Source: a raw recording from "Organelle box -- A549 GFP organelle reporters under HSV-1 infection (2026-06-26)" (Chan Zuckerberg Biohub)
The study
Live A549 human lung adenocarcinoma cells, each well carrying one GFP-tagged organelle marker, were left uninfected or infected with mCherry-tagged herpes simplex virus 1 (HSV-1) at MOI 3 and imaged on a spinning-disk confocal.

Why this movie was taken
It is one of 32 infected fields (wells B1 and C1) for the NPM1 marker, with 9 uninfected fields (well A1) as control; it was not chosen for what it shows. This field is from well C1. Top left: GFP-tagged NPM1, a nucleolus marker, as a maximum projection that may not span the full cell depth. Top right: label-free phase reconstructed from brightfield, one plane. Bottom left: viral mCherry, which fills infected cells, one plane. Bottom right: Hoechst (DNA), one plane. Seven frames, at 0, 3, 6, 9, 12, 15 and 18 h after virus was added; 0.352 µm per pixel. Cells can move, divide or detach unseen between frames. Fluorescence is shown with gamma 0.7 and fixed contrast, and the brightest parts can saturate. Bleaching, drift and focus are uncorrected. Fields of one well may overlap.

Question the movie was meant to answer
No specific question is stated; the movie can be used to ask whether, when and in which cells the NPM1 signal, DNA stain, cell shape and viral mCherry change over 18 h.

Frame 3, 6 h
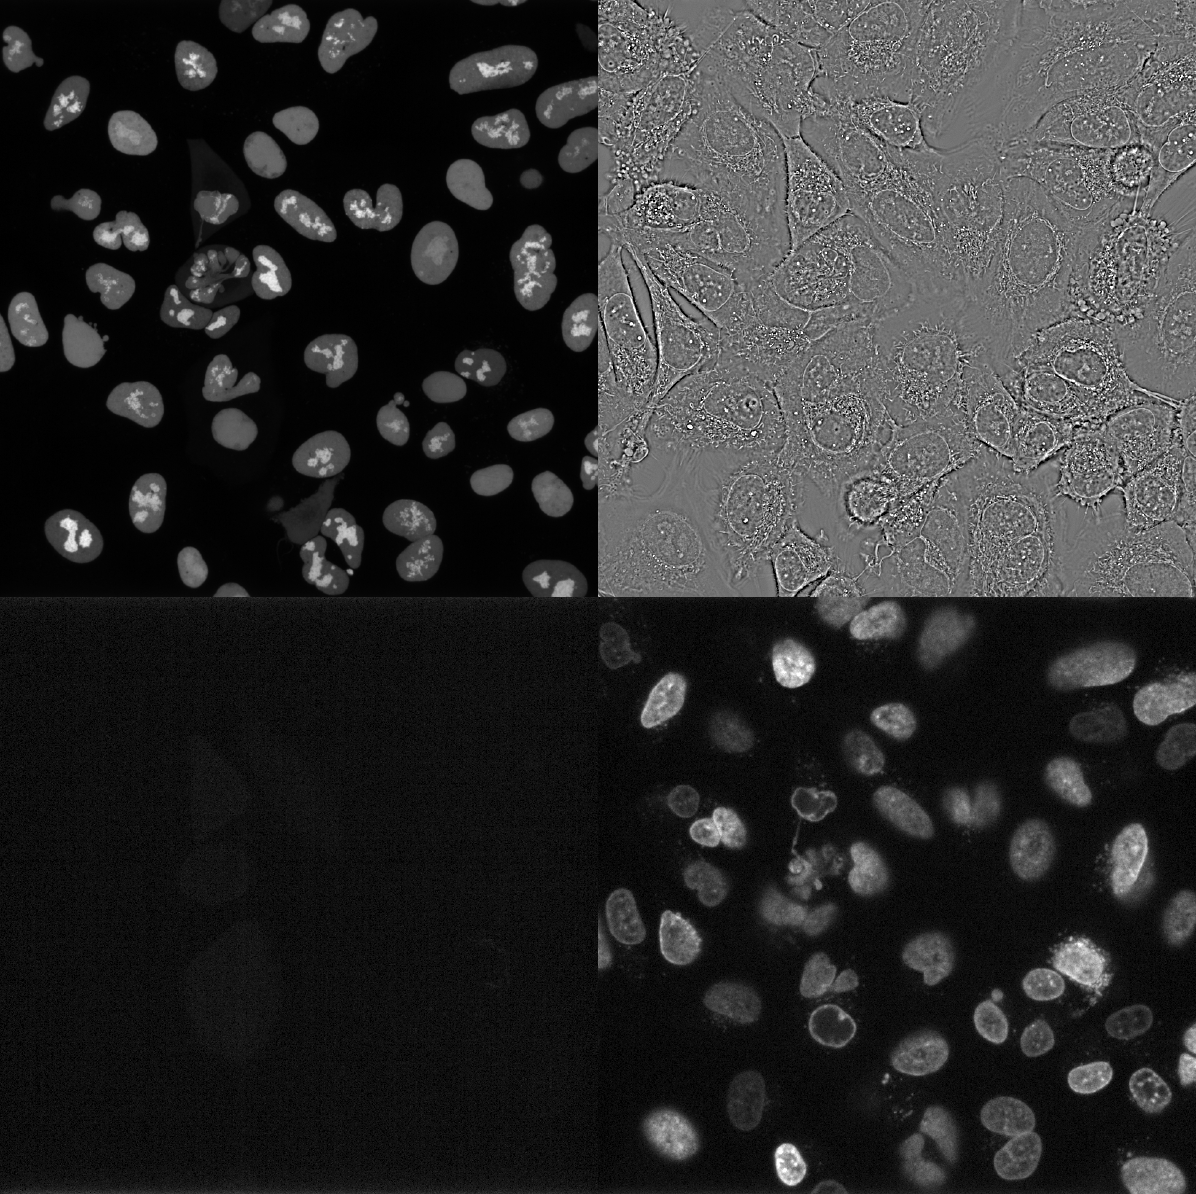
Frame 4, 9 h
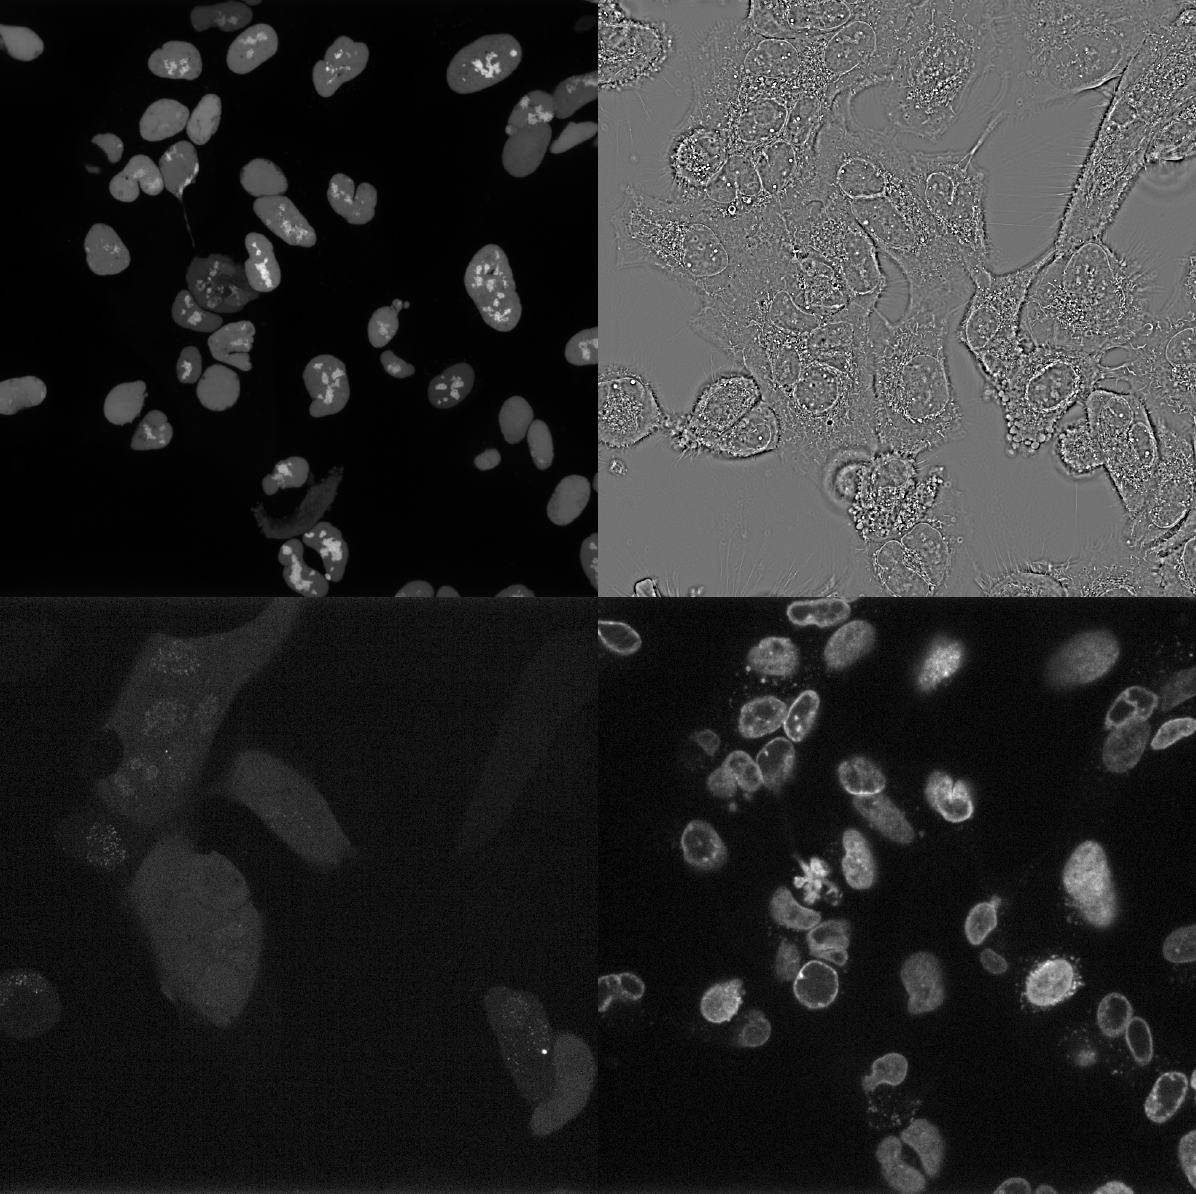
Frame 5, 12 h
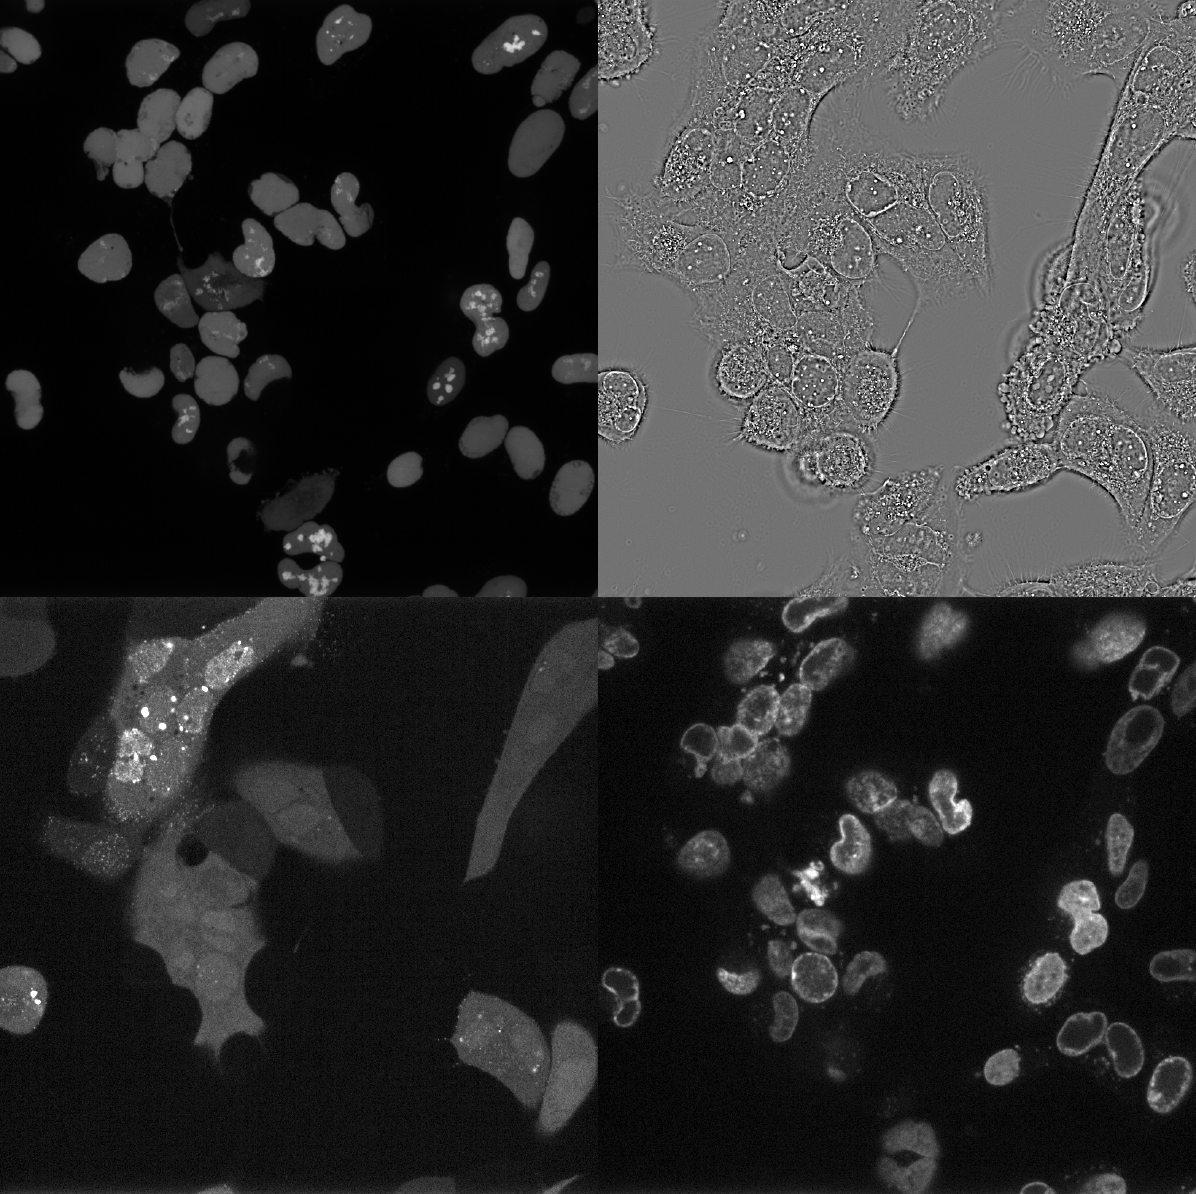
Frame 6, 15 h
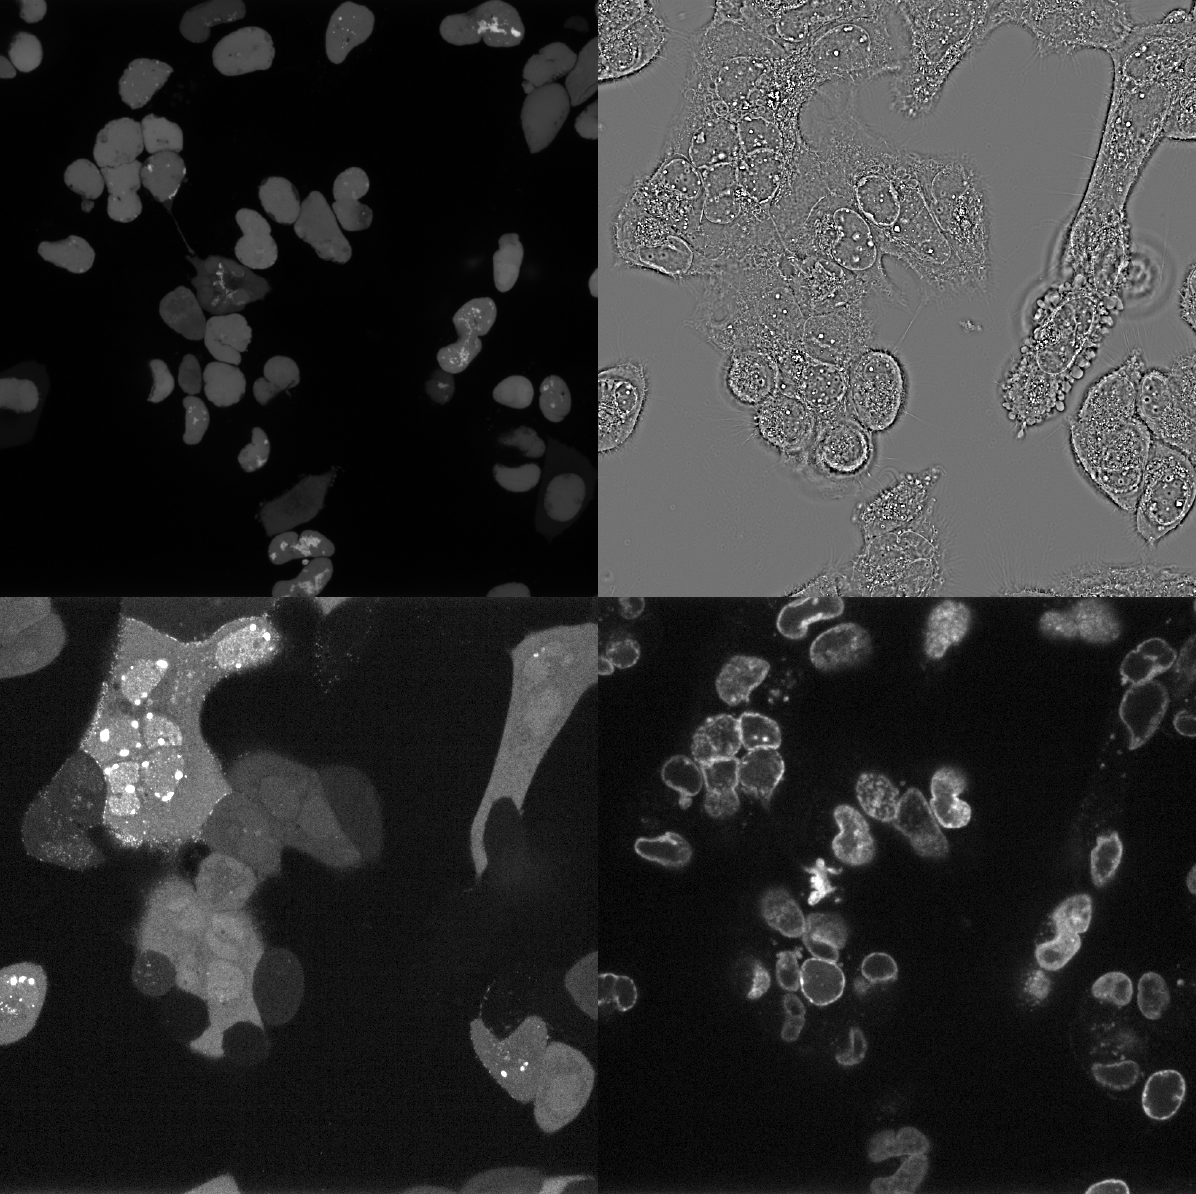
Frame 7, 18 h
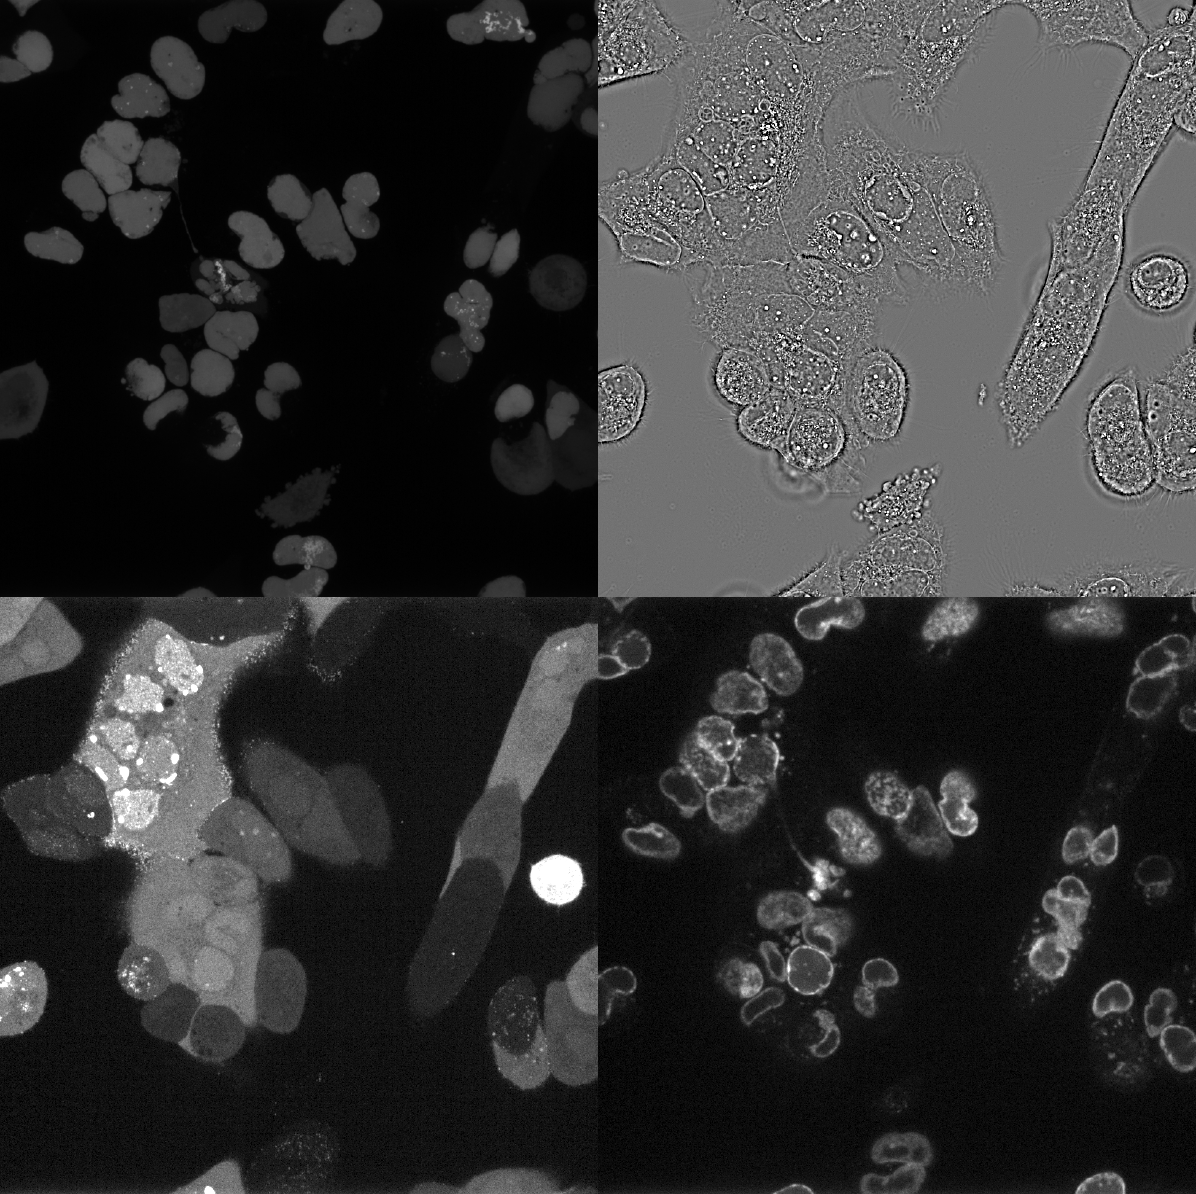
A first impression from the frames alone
Chromatin stays condensed while NPM1 leaves the nucleus and later refills nuclear lobes. Between 6 and 9 h the lobed nucleus becomes a bright, ragged Hoechst cluster and NPM1 fills the cell body. By 18 h NPM1 has returned to several lobes although chromatin remains condensed. Ordinary mitotic exit should decondense chromatin as import resumes. A slipped mitosis in an infected cell, or envelope rupture and resealing around collapsed chromatin, could separate these events.

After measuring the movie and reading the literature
One nucleus leaks, collapses, then refills in lobes
In one herpes-infected cell with a many-lobed nucleus, the nuclear protein NPM1 spread through the cell while the DNA collapsed into a tight ragged clump, and hours later NPM1 gathered again in lobes beside the clump that show little DNA stain in the one plane filmed.

First, what is missing: no lamin, pore, import or phospho-H3 marker was filmed, Hoechst is a single plane, and the full sequence was seen in one cell. Rupture, resealing and import are therefore inferences.

The observation itself holds. One A549 cell starts with a petal-shaped nucleus joined by a thin DNA- and NPM1-bearing thread to a neighbour. At 6 h its petals hold NPM1 and DNA. At 9 and 12 h NPM1 lies almost evenly through a flat cell, with nucleolus-like granules left on or beside a ragged, bright DNA clump. The clump persists to 18 h. NPM1 begins to regather by 15 h, and by 18 h three measured lobes are four to five times brighter than adjoining cytoplasm, while other nuclei dim.

The refilled lobes flank the clump and look DNA-poor. This needs care. A large area of low Hoechst is common: 31 of 109 infected and 12 of 80 uninfected nuclear objects at 18 h match or exceed the target's 45%. The unusual feature is the pairing with a bright clump, met by 2 of 109 infected and 0 of 80 uninfected objects; in the second, bright DNA lies at the rim. Could imaging have produced it? Projection or misregistration cannot easily give spill followed by return in a tracked cell, and channels agree within 0.4 px. But NPM1 is a projection and Hoechst one plane, so hidden DNA in the lobes is not excluded. Single-plane mCherry supports the lobes at 15 h (r=0.67) and only weakly at 18 h (0.33).

The simplest reading is failed barrier, central collapse of chromatin, then partial recovery of a compartment. A failed mitosis is the main rival: control mitoses also pair bright chromatin with spilled NPM1, but this cell is not seen to round, and its chromatin stays tight after refilling. Swollen viral compartments may help to form lobes.

Other infected cells argue against a general process. Nine late-spilling cells kept smooth outlines with rim chromatin, and of four filmed 3-6 h after the spill none refilled. The claim is thus limited to this nucleus, abnormal before viral mCherry appeared; infection as cause is untested.

The record has no paper. The nearest opened paper shows rupture, mixing and envelope re-formation in fragmented, bridge-linked cancer nuclei; resealing generally and NPM1 redistribution by HSV-1 are also known. What ten searches did not find is NPM1 refilling DNA-poor lobes beside still-collapsed chromatin. I rate it an unusual single case of a known kind. Lamin, import and phospho-H3 reporters with a Hoechst stack, every few minutes from 6 h, would decide.

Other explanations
1. Abortive or slipped mitosis, or premature condensation (about 30%): control mitoses also join bright chromatin with spilled NPM1. Against: no rounding, plate or separation in any of three frames from 9 to 15 h, NPM1 granules persist, chromatin stays tight. A brief rounding between frames is not excluded.
2. Viral replication compartments swelling into chromatin-poor lobes (about 12%, may also combine with the best reading): fits dim, NPM1- and mCherry-rich lobes and the many dim nuclei; does not explain the spill, and chromatin is central rather than at the rim.
3. Overlapping cells, misregistration or projection (about 5%): registration within 0.4 px, continuous tracking, and two 15 h lobes also brighter in single-plane mCherry (284-297 against 195-200). Against that support: the NPM1-mCherry correlation falls from 0.67 at 15 h to 0.33 at 18 h, where two of three lobes barely exceed their surroundings (345 against 333, 341 against 319).
4. Dying cell with pyknotic chromatin, or NPM1 in vesicles without nuclear envelope (about 3%): not excluded without a marker; the cell persists 9 h and NPM1 is reconcentrated.

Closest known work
Nearest, opened: PMC5527285: cancer cells depleted of myosin phosphatase rupture their nuclei, NLS cargo mixes with cytoplasm for about 15 min, fragments stay joined by thin chromatin bridges, and envelope re-forms over bare chromatin. Same: fragmented, bridge-linked nuclei with transient compartment loss. Left as new: hours-long spill, chromatin collapsed to the centre, and refilled lobes that look DNA-poor, in one infected cell.
PMC13618999 (opened): review of rupture and resealing, including chromatin compaction at rupture sites.
PMC8080619 (opened): micronucleus rupture is frequent and irreversible; here NPM1 returns.
PMC6414625 (opened): lamin loss in Drosophila cells compacts chromatin away from an envelope of unchanged volume; milder, no virus.
PMC6721583 (opened): premature condensation in micronucleated and multinucleated cells; bears on rival 1.
PMC13757682 (opened): HSV-1 moves NPM1 out of nucleoli and chromatin to the rim; here the chromatin is central.
PMC3019417 (abstract only): B23/NPM1 redistribution in HSV-1 infection.

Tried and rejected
Phase correlation found no channel misregistration. Automatic watershed took in neighbours and was dropped for hand outlines. First hand-placed lobe points gave Hoechst 263 and 210 for two of four lobes because they sat beside or on the clump; segmented lobes replaced them, but those were preselected for low Hoechst. The low-Hoechst fraction alone failed as a distinguishing test. Loose Hoechst filters returned 318 and 226 mostly ordinary nuclei and were judged by eye. A reading of an earlier leaky cell (38, 28, 28 at 0, 3, 6 h) used a non-specific mask, so no resealing is claimed there. Total spill area per frame mixes mitosis, weak baseline and late spill, so it gives no rate.

